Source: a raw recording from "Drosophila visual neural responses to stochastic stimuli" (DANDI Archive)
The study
The authors image neurons of the motion-detection circuit in the optic lobe of living fruit flies during visual stimulation. They manipulate single cell types, mainly through ion channel expression, to ask how input timing sets the speed tuning of motion detection. T4 (light edges) and T5 (dark edges) are direction-selective; T4 receives excitation from Mi1 and Tm3 and inhibition from Mi4 and CT1.

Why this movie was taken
It is one of many recordings across genotypes and controls, not chosen for its content. This female has Mi4 synapses blocked by tetanus toxin; T4 and T5 express GCaMP6f (brighter when calcium rises). Two-photon, 930 nm excitation. Left: fluorescence, fixed contrast. Right: dF/F against each pixel's 25th percentile in the clip, from -75.5% (black) to +451.3% (white), dim pixels damped. The clip is the first 780 of 12762 raw frames, 4 averaged per frame (about 0.31 s), 0 to 59.69 s at the stated 13 Hz (the series header says 3 Hz). Stimulus timing and scale are not stored. Stored frames appear motion-corrected; 46 strongly shifted raw frames were moved back, leaving black margins and possible jumps. Residual motion can mimic dF/F changes; stripes or uniform flicker are probably stray stimulus light.

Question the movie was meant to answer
Does T4/T5 calcium signal change during this period, where and when, and can any change be separated from movement or stray light?

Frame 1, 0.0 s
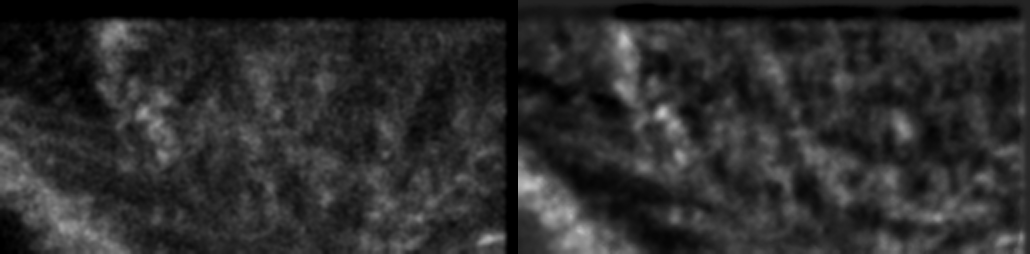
T4 and T5 are the first direction-selective neurons in the fly's ON and OFF motion pathways. T4 dendrites in the medulla compare inputs from neighbouring points in visual space: Mi1 and Tm3 excite them, while Mi4 and CT1 inhibit them at offset positions. T5 does the equivalent for dark edges in the lobula, and both send axons to direction-specific layers of the lobula plate. Here tetanus toxin cleaves synaptobrevin in Mi4, so T4 should lack one inhibitory arm while T5, which Mi4 does not directly serve, should be less affected. The experiment asks how that loss changes motion tuning, but one clip without stimulus times cannot show it.

GCaMP6f fills a fine, grainy neuropil of intermingled T4/T5 processes, densest in an oblique band at one corner and in a patchy strand nearby; a darker, weakly labelled zone separates them. I cannot tell which layer, or which of T4 and T5, each belongs to. Both structures already sit above their low-baseline reference, so calcium may be raised at the start. However, the bright band borders a strip that is at or below baseline, a pairing that displaced tissue would also produce, so this frame alone does not establish activity.

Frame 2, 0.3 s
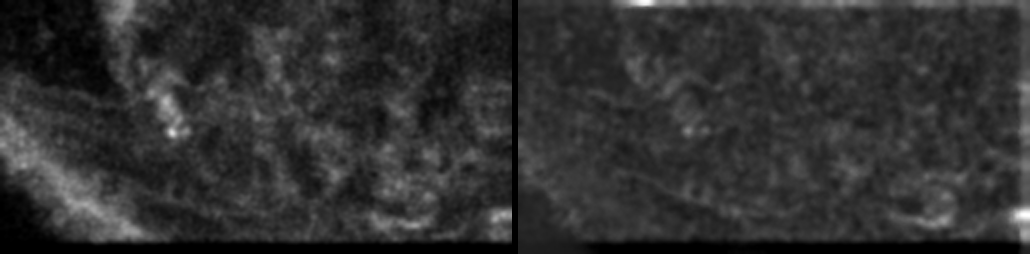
The T4/T5 neuropil has moved rather than quietened. The band, the patchy strand and the processes between them are all displaced together, and the empty margin has switched to the opposite edge. The band stays bright in raw fluorescence while its dF/F falls nearly to reference. GCaMP6f can decay appreciably in 0.3 s, but calcium clearance would dim the band where it lies, not carry the whole tissue along. The raised band beside a below-baseline strip at the start is therefore mostly displaced tissue.

With the tissue nearer its usual position, most T4/T5 processes sit close to their low baseline, and thin processes and curved profiles look crisper. A small loop of neurites beside the far edge of the field, and part of the strand, remain modestly above reference. That could be local calcium, but the loop's sharp outline suggests leftover misalignment or a focal shift. No response to a visual stimulus, and no effect of blocking Mi4, can be read from this step.

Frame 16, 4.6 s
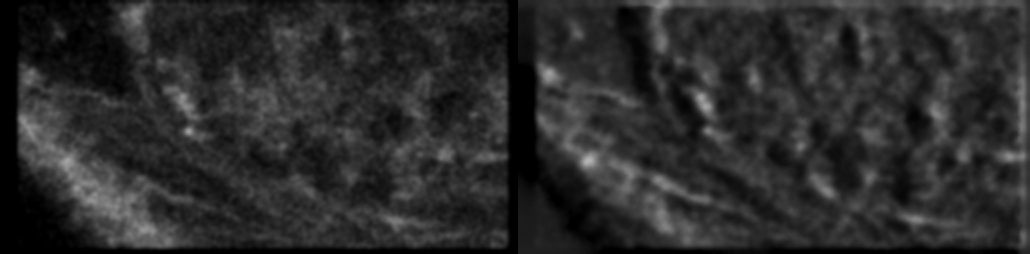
The T4/T5 tissue mostly drifts and then jumps, with one brief local brightening that could be calcium. Around 0.9 s the tip of the patchy strand becomes brighter in GCaMP6f fluorescence as well as dF/F, while the neighbouring band hardly changes, and it fades by about 1.8 s. That is a plausible time course for a GCaMP6f transient in a few processes. However, the small loop of neurites disappears as long, thin neurites come into view, so the plane was probably changing depth too, and a single brief rise cannot exclude that. The loop's loss supports a focal or alignment cause.

By 2.5 s most of the neuropil sits near its low baseline. Between 3.1 and 4.0 s the whole tissue shifts together, through brain movement or a registration jump, giving the band, strand and neurites paired raised and lowered edges. Their fluorescence does not rise to match, so I see no widespread activation of T4 or T5.

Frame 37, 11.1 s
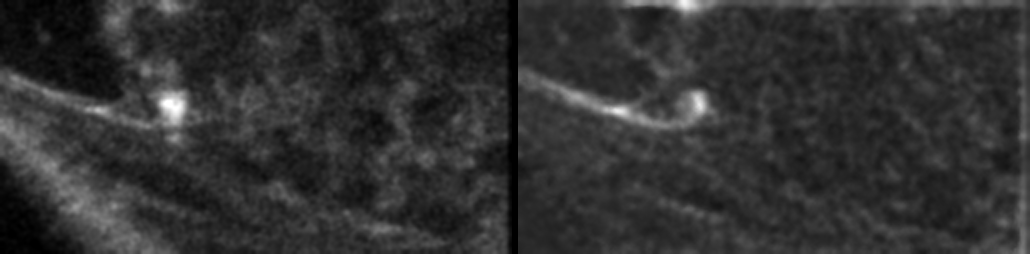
A single T4 or T5 process, or a few bundled together, now gives the clip's best candidate so far for a calcium rise. The tip of the patchy strand begins to brighten at 10.8 s, and by 11.1 s a thin neurite and the swelling it runs into are the brightest structures in GCaMP6f fluorescence and in dF/F, along with a spot at the field's edge. The broad band and most other neuropil stay near reference. Calcium filling one neurite and its arbor would produce this pattern; stray light would not follow a neurite, and sideways movement would give paired raised and lowered edges throughout.

Those paired edges at 4.6 s return almost identically at 6.8 s and are gone at 5.5 and 8.0 s, which confirms repeated displacement. At 11.1 s, by contrast, the texture of the neuropil away from the strand still matches its resting form, so a change of plane is an unlikely cause of the flare, although a small one near the strand cannot be excluded. A decay in place would favour calcium. Lost Mi4 inhibition could raise excitability, but nothing here tests that.

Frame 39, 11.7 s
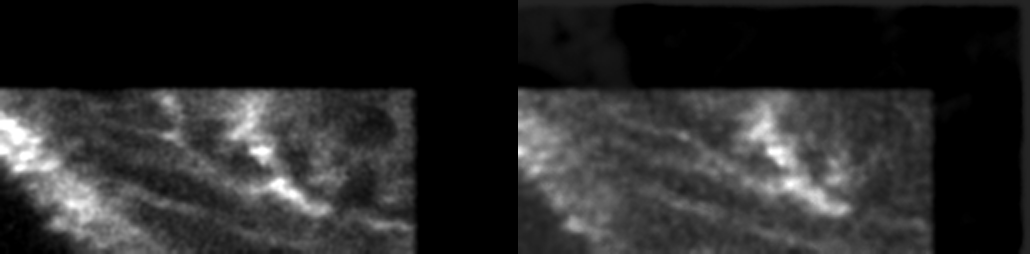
Activity has probably moved on from the first T4/T5 arbor to its neighbours. At 11.4 s the neurite and swelling at the strand tip are still bright while processes just beyond them light up; by 11.7 s the swelling is only a dim spot in place, and a beaded strand of processes farther along is the brightest structure in GCaMP6f fluorescence and dF/F. The near end of the broad band brightens at the same time. Fading in place beside a new rise is what calcium clearance in one arbor and influx in the next would produce.

The whole image also jumps, so realigning it leaves empty margins over about a third of the field's height. The jump appears abruptly and is then held, and once it is undone the dark gaps between profiles and the thin neurites beside the band lie within about 1% of the field of their former places. The plane has therefore probably not changed much, and the jump may be a registration error rather than a lurch of the brain; no body movement is visible to decide. The part of the field lost to the margins cannot be judged.

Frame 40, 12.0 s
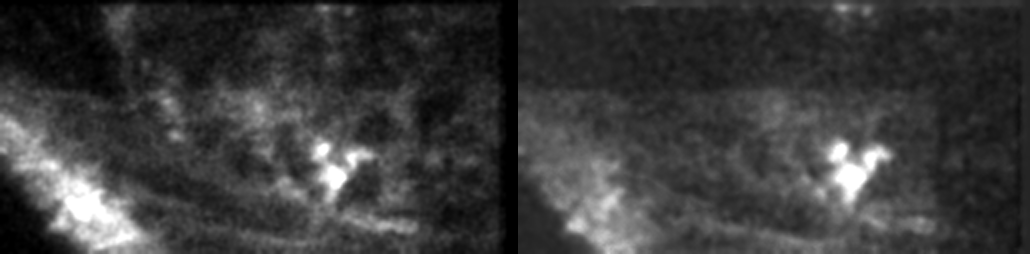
Calcium has probably risen in the next set of T4/T5 arbors, still farther from the strand tip: a small branched cluster now outshines everything around it. The cluster, a swelling with two lobes and a tapering stalk, is intense in both GCaMP6f fluorescence and dF/F, while most nearby neuropil stays near reference. The patchy strand has its resting form back and is dim, so the tissue is in its usual plane and the arbors that were bright at 11.1 and 11.7 s have faded. A bright arbor merely brought into focus is therefore a poor explanation, and stray light would not be so confined.

The broad band brightens too, and its peak has moved along its length from the end near the strand toward the far side, in step with the arbors. That suggests the band holds another compartment of the same cells, perhaps their dendrites.

The large image displacement ends as abruptly as it began, having lasted about 0.6 s; faint steps remain along its borders because this average mixes displaced and returned raw frames.

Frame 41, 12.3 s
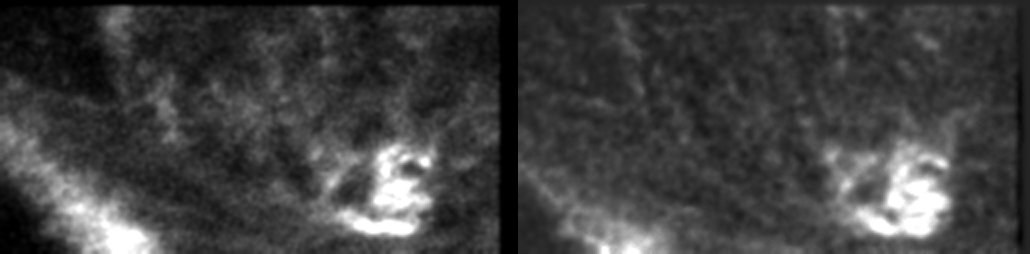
Calcium has probably risen in a neighbouring group of T4/T5 arbors as the first ones fell, continuing a steady advance toward the far edge. A tangle of looped processes beside the earlier cluster brightens intensely in GCaMP6f fluorescence and dF/F, including a streak already faintly visible at 12.0 s. A dim forked process of similar shape remains about where the cluster was, as if that arbor faded in place. The patchy strand is unchanged, so neither sideways motion, stray light nor a change of plane explains this well.

The optic lobe is arranged retinotopically (PMC5582866), so a stimulus crossing visual space would recruit neighbouring T4/T5 arbors in turn, though its timing is not stored. Such a complete fade in 0.3 s is fast for GCaMP6f, though easier if the header's 3 Hz is right. The broad band is dimmer overall, but its bright patch has moved farther along, keeping pace with the arbors. Two compartments advancing together is what one retinotopic wave of activity through the same cells would produce.

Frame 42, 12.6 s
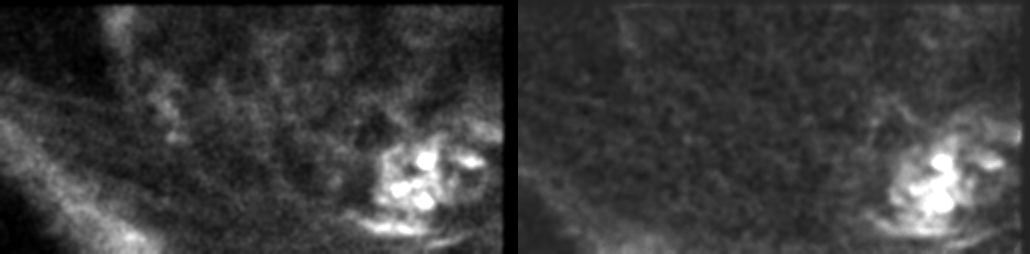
Calcium activity is probably moving on through neighbouring T4/T5 arbors, toward the far edge of the field. The looped tangle dims on its trailing side and is replaced by rounded, bouton-like swellings slightly farther along, while new processes brighten beyond them in both GCaMP6f fluorescence and dF/F. The dim forked process left at 12.3 s has largely gone, and the streak beneath the tangle persists but weakens.

The patchy strand and band keep their places and the strand keeps its resting texture, so movement in any direction is a poor explanation, and stray light would not pick out individual arbors. The active zone has advanced by roughly a third of the field's width per second since 11.1 s, an even pace that suits something crossing the fly's view, though without stimulus times this is a guess. The band's bright patch has reached the far end of its visible part and is leaving the field, which accounts for its dimming. Nothing here isolates the effect of silencing Mi4.

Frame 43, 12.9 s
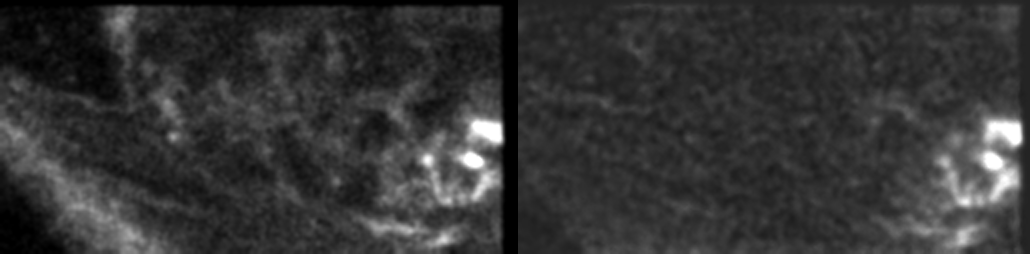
Calcium has probably risen in a further set of T4/T5 arbors, those nearest the far edge, while the previous set fell. The clearest evidence is a compact swelling that was only modestly bright at 12.6 s and now intensifies in the same place, in both GCaMP6f fluorescence and dF/F. A weakly labelled process just beyond it also flares, and is cut off by the edge of the field. Where the bouton-like swellings were, one small spot remains in place but much dimmer, consistent with calcium being cleared, and a beaded arc of thin processes replaces most of the tangle.

The patchy strand holds position and texture, arguing against movement or a change of plane there, and the broad band is back near reference, its bright patch having passed out of view. The direction matches the earlier steps, as expected if something crossed the fly's view, though this is still a guess. Neither the stimulus nor the effect of Mi4 block can be read here.

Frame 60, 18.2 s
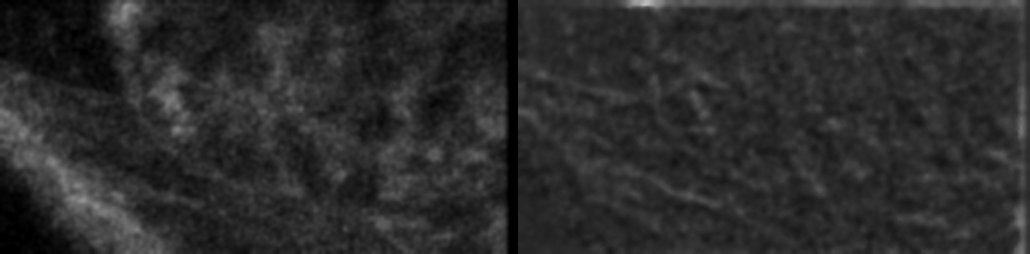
The T4/T5 arbors have gone quiet, ending a sweep of about two seconds: a weak glow remains at the far edge at 13.2 s, and by 13.5 s all the bright swellings and processes are gone; they have not returned by 18.2 s. Cells probably cleared the calcium once their input stopped, and GCaMP6f can fall this far in the time. The strand, band and thin neurites look as they did while the arbors were bright, which favours falling calcium over a change of plane.

The unlabelled corners beside the tissue stay slightly brighter than before the sweep, as stray stimulus light would make them. In four of five companion recordings from other flies, controls among them, arbors also light up in a travelling sequence at about 11 to 14 s, and in four the background brightens over the same seconds. A light edge crossing the screen is therefore the likely cause, and light edges are T4's stimulus.

Later, thin neurites faintly gain and lose dF/F together, as small displacements would produce; the brighter border at 18.2 s is a shifting-margin effect.

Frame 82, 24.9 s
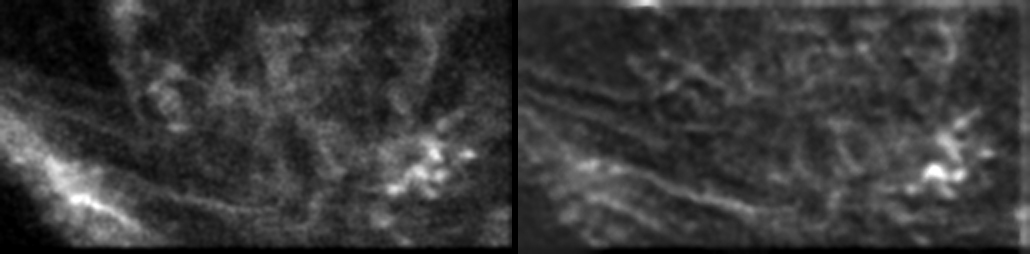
Calcium has probably risen again in the arbors around the strand tip and passed outward once more. The neuropil stays quiet until 23.1 s, except for a short process near the far edge that brightens around 21.5 s and then partly fades. At 23.4 to 23.7 s the tip of the patchy strand flares in place in GCaMP6f fluorescence and dF/F, and a thin neurite beyond it becomes visible. A weaker brightening then crosses the middle of the neuropil at 24.0 to 24.6 s; by 24.9 s the strand tip is dim, and bouton-like swellings near the far edge and a narrow streak in the broad band are bright.

This repeats the earlier order at a similar pace, about 12.5 s later. Four of five companion recordings also show activity at about 24 to 25 s, so a repeated stimulus is more likely than chance brain movement. The tissue is nevertheless displaced by about 3% of the field's height, the strand has changed form and thin neurites are sharper, so a depth shift probably contributes here, especially to the band's brightening, which unlike before does not travel along it.

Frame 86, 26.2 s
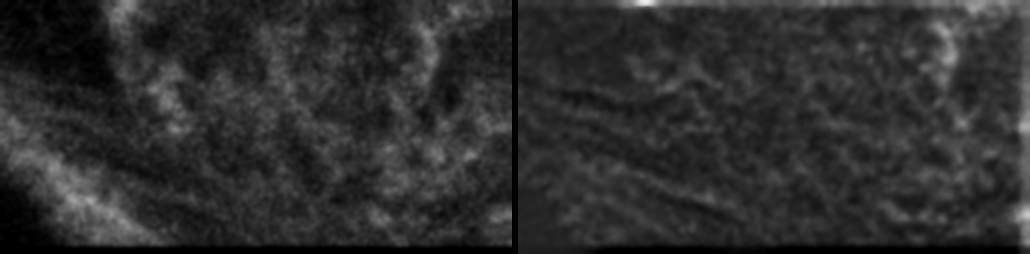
A few T4/T5 arbors near the far edge have probably completed a calcium transient, and this time its decay can be followed in place. At 25.2 s three bouton-like swellings, two of them joined by a thin process, reach their peak in GCaMP6f fluorescence and dF/F. They are much dimmer but still recognisable at the same positions by 25.5 s, and almost back to the surrounding level by 26.2 s. A steep fall with a fainter tail suits calcium clearance and GCaMP6f kinetics, and neither sideways motion nor stray light would produce it.

As they fade, a neighbouring curved process brightens until 25.8 s, and a spot at the field's edge flares. This is compatible with recruitment of other arbors, though not as one clean sweep. Some focal change remains likely: the swellings' arrangement altered between 24.9 and 25.2 s, and the broad band and its thin neurite gradually lose sharpness and brightness. Stimulus tuning and the effect of Mi4 block remain untested.

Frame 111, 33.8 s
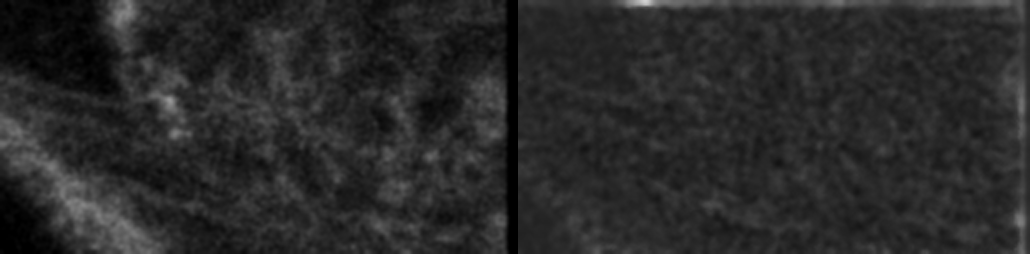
The last active T4/T5 arbor returns to rest, and the neuropil then stays quiet to 33.8 s. The curved process near the far edge is still recognisable in place but dimmer at 27.4 s, and is gone by 30.2 s. At 30.2 s the patchy strand, band and short processes at the far edge look much as they did at 26.2 s, so a similar plane is back in view without the bright arbor. That favours calcium clearance over loss of focus. The fall over more than a second is slower than GCaMP6f decay usually requires, so some input or residual calcium probably lingered.

The unlabelled background is now dimmer than before this bout, and in four companion recordings stray light falls between about 22 and 26 s. The stimulus was therefore probably a dark edge, which T5 detects, following the light edge near 12 s.

At 28.6 s the strand changes form and thin neurites gain strong paired raised and lowered edges, which indicates displacement, probably with a change of depth. Weaker versions come and go until 32.6 s. The tissue is still moving without bright arbors appearing, evidence that such movement alone does not produce the flares.

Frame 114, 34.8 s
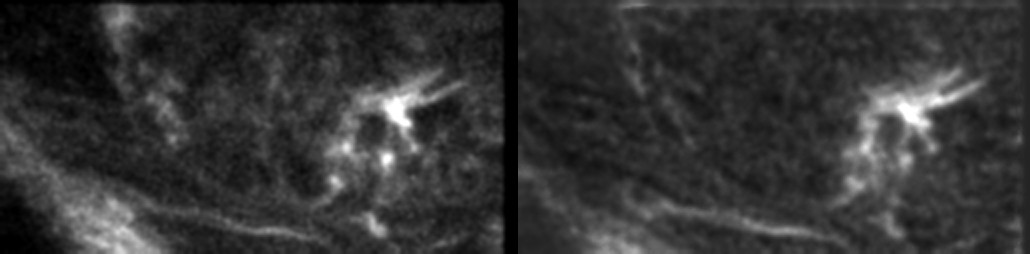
Calcium has probably risen in a branched T4/T5 arbor near the far edge, part of which brightens in place. A rounded patch at the field's edge brightens first, at 34.2 s. By 34.5 s a stalk from that side feeds a fork ending in bouton-like swellings. At 34.8 s the fork and two of its swellings keep their positions while the junction becomes far brighter in GCaMP6f fluorescence and dF/F, and beaded branches light up beside it, toward the strand. Several cells' processes may overlap here.

The spread now runs inward from the far edge, opposite to the earlier sequences, as a stimulus moving the other way would produce. The broad band begins to brighten at its far end, the end nearest these arbors, again as if it held another compartment of the same cells.

The edge stalk is replaced by two shorter ones, so some processes did change. The patchy strand is displaced by only about 1% of the field's height and keeps its resting texture, however, so a change of plane is unlikely to explain the flare. Nothing tests the Mi4 block.

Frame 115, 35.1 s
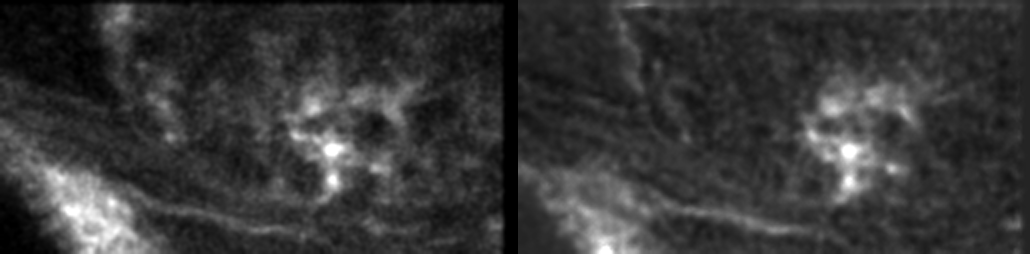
Calcium has probably risen in the beaded T4/T5 branches while the junction that peaked at 34.8 s fell, so activity continues inward from the far edge. A swelling low on these branches stays nearly in place and brightens in both GCaMP6f fluorescence and dF/F. Just above it, another becomes the brightest point, roughly where a dimmer swelling lay. Faint traces of the junction and stalks remain, as expected if those processes faded in place, although so steep a loss in 0.3 s is fast for GCaMP6f.

The strand and thin neurite hold position and the strand keeps its resting texture, so movement is a poor explanation, and stray light would not redistribute along branches. The branches do alter shape and faint parallel neurites appear beside the band, so a small depth change there is possible. The band brightens further, and its brightest part has moved along it in the same direction as the arbors, which makes calcium in the same cells the simpler reading. A stimulus crossing the retinotopic map in the opposite direction to the earlier sequences is a plausible cause.

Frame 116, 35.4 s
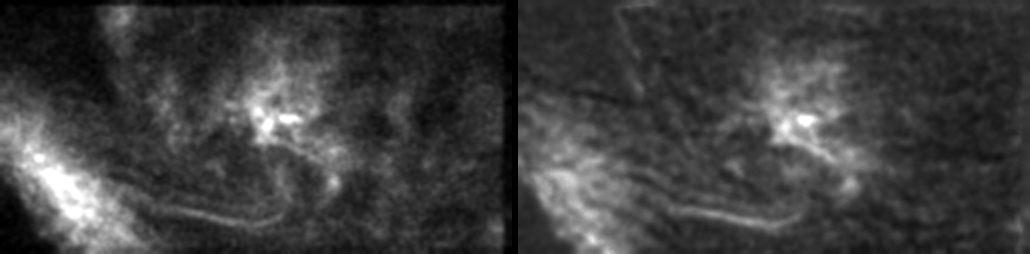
Calcium has probably risen in a third set of T4/T5 processes, still closer to the strand, while the beaded branches active at 35.1 s fell. A compact arbor with two intense spots now dominates both GCaMP6f fluorescence and dF/F, and an oblique neurite runs from it back toward the earlier branches. The low swelling there stays in place but is much dimmer, as calcium clearance would produce, while the former brightest swelling is lost. Because that anchor has not moved, simple sideways motion cannot explain the inward step.

The broad band's brightest part has moved inward along it as well, so two compartments now advance together, as recruitment across a retinotopic map predicts. The thin neurite beside the band ends in an upturned hook near the newly active zone; it could be the axon that links the two, although the junction cannot be traced.

Some displacement contributes: the patchy strand blurs slightly and paired edges appear beside the band. That may change which processes are seen, but it does not predict an ordered advance.

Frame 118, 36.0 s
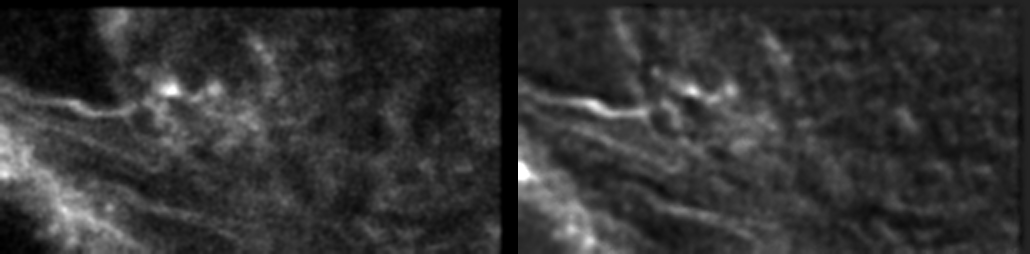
Calcium has probably risen in one T4 or T5 neurite and the boutons beside it at the tip of the patchy strand, completing an inward progression from the far edge. At 35.7 s the two intense spots have gone and dimmer branched processes lie nearer the strand, while the low swelling fades almost in place. By 36.0 s most of these branches are lost; two linked boutons and a neurite leading toward the strand tip dominate both GCaMP6f fluorescence and dF/F, and only the end of the band nearest the strand stays bright.

This is about where the earlier sequences began, and the order is reversed over some 1.8 s at nearly the same pace, a little under a third of the field's width per second. A stimulus crossing the retinotopic map the other way is the likely cause; because T4/T5 subtypes prefer different directions, different cells could be involved.

The tissue is displaced by about 2% of the field's height, and parallel neurites sharpen with paired edges. The neuropil near the far edge matches its resting form, however, so a large change of plane did not occur.

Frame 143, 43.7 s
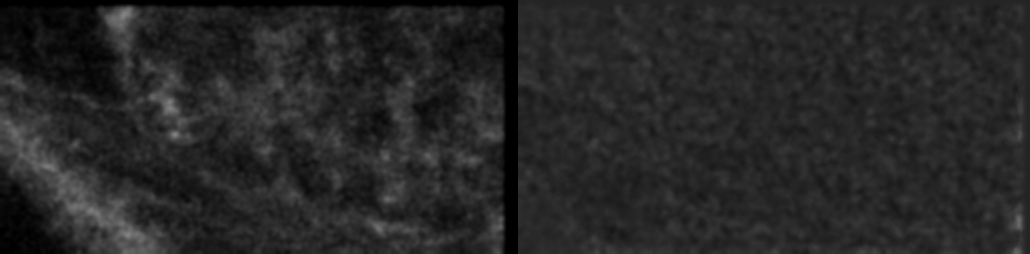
The T4/T5 arbors have returned to rest and stay quiet for about seven seconds. At 36.3 s the bright neurite and linked boutons are still recognisable in place but much dimmer, and the tissue is still displaced by nearly as much as at 36.0 s; by 36.9 s they are gone. A fall that comes before the tissue returns favours calcium clearance over loss of focus. By 43.7 s almost all the neuropil is at its low baseline.

At 40.9 to 41.2 s the strand narrows and thin neurites regain paired edges, indicating displacement. One faint neurite reappears about where the bright one ran at 36.0 s, with only a small dF/F rise. If the plane was similar, displacement alone does not explain the earlier brightness.

The unlabelled background is brighter after this bout than before it, and in four companion recordings stray light rises between about 33 and 37 s. The inward sweep was therefore probably driven by a light edge moving the opposite way to the one near 12 s. The Mi4 block remains untested.

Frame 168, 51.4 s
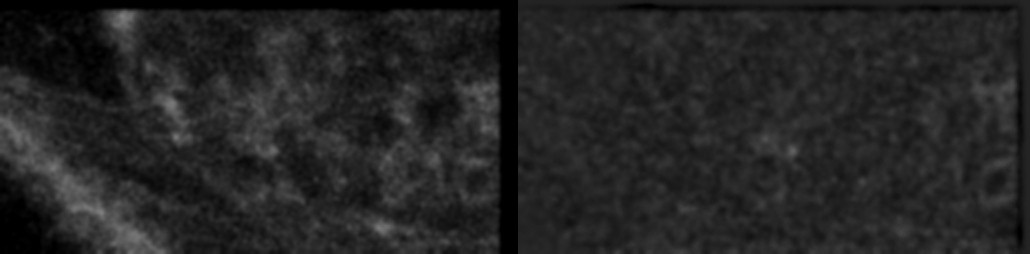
The T4/T5 arbors have probably carried a second inward sweep, weaker than the last, and since returned to rest. A patch near the far edge brightens at 46.8 s; at 47.4 s a looped process, a swelling and a curved neurite between there and the patchy strand shine in both GCaMP6f fluorescence and dF/F; at 48.0 s a branched arbor closer in leads, and at 48.3 s a short process at the strand tip. All are dim by 48.9 s. The strand keeps its resting texture to 48.0 s, so a change of plane is unlikely. The broad band shows no rise this time, unlike in the sweep near 35 s.

The unlabelled background dims after this sweep, and in four companion recordings stray light falls at about 46 to 49 s, so a dark edge is the probable stimulus. T5 would then be active, and a band belonging to T4 dendrites would stay dark; that assignment is a guess.

A small spot at the middle of the neuropil rises in place from about 49 s, peaks at 50.8 s and fades by 52 s, possibly calcium in a single bouton. A small loop near the far edge at 51.4 s rises only weakly, as slow drift could produce.

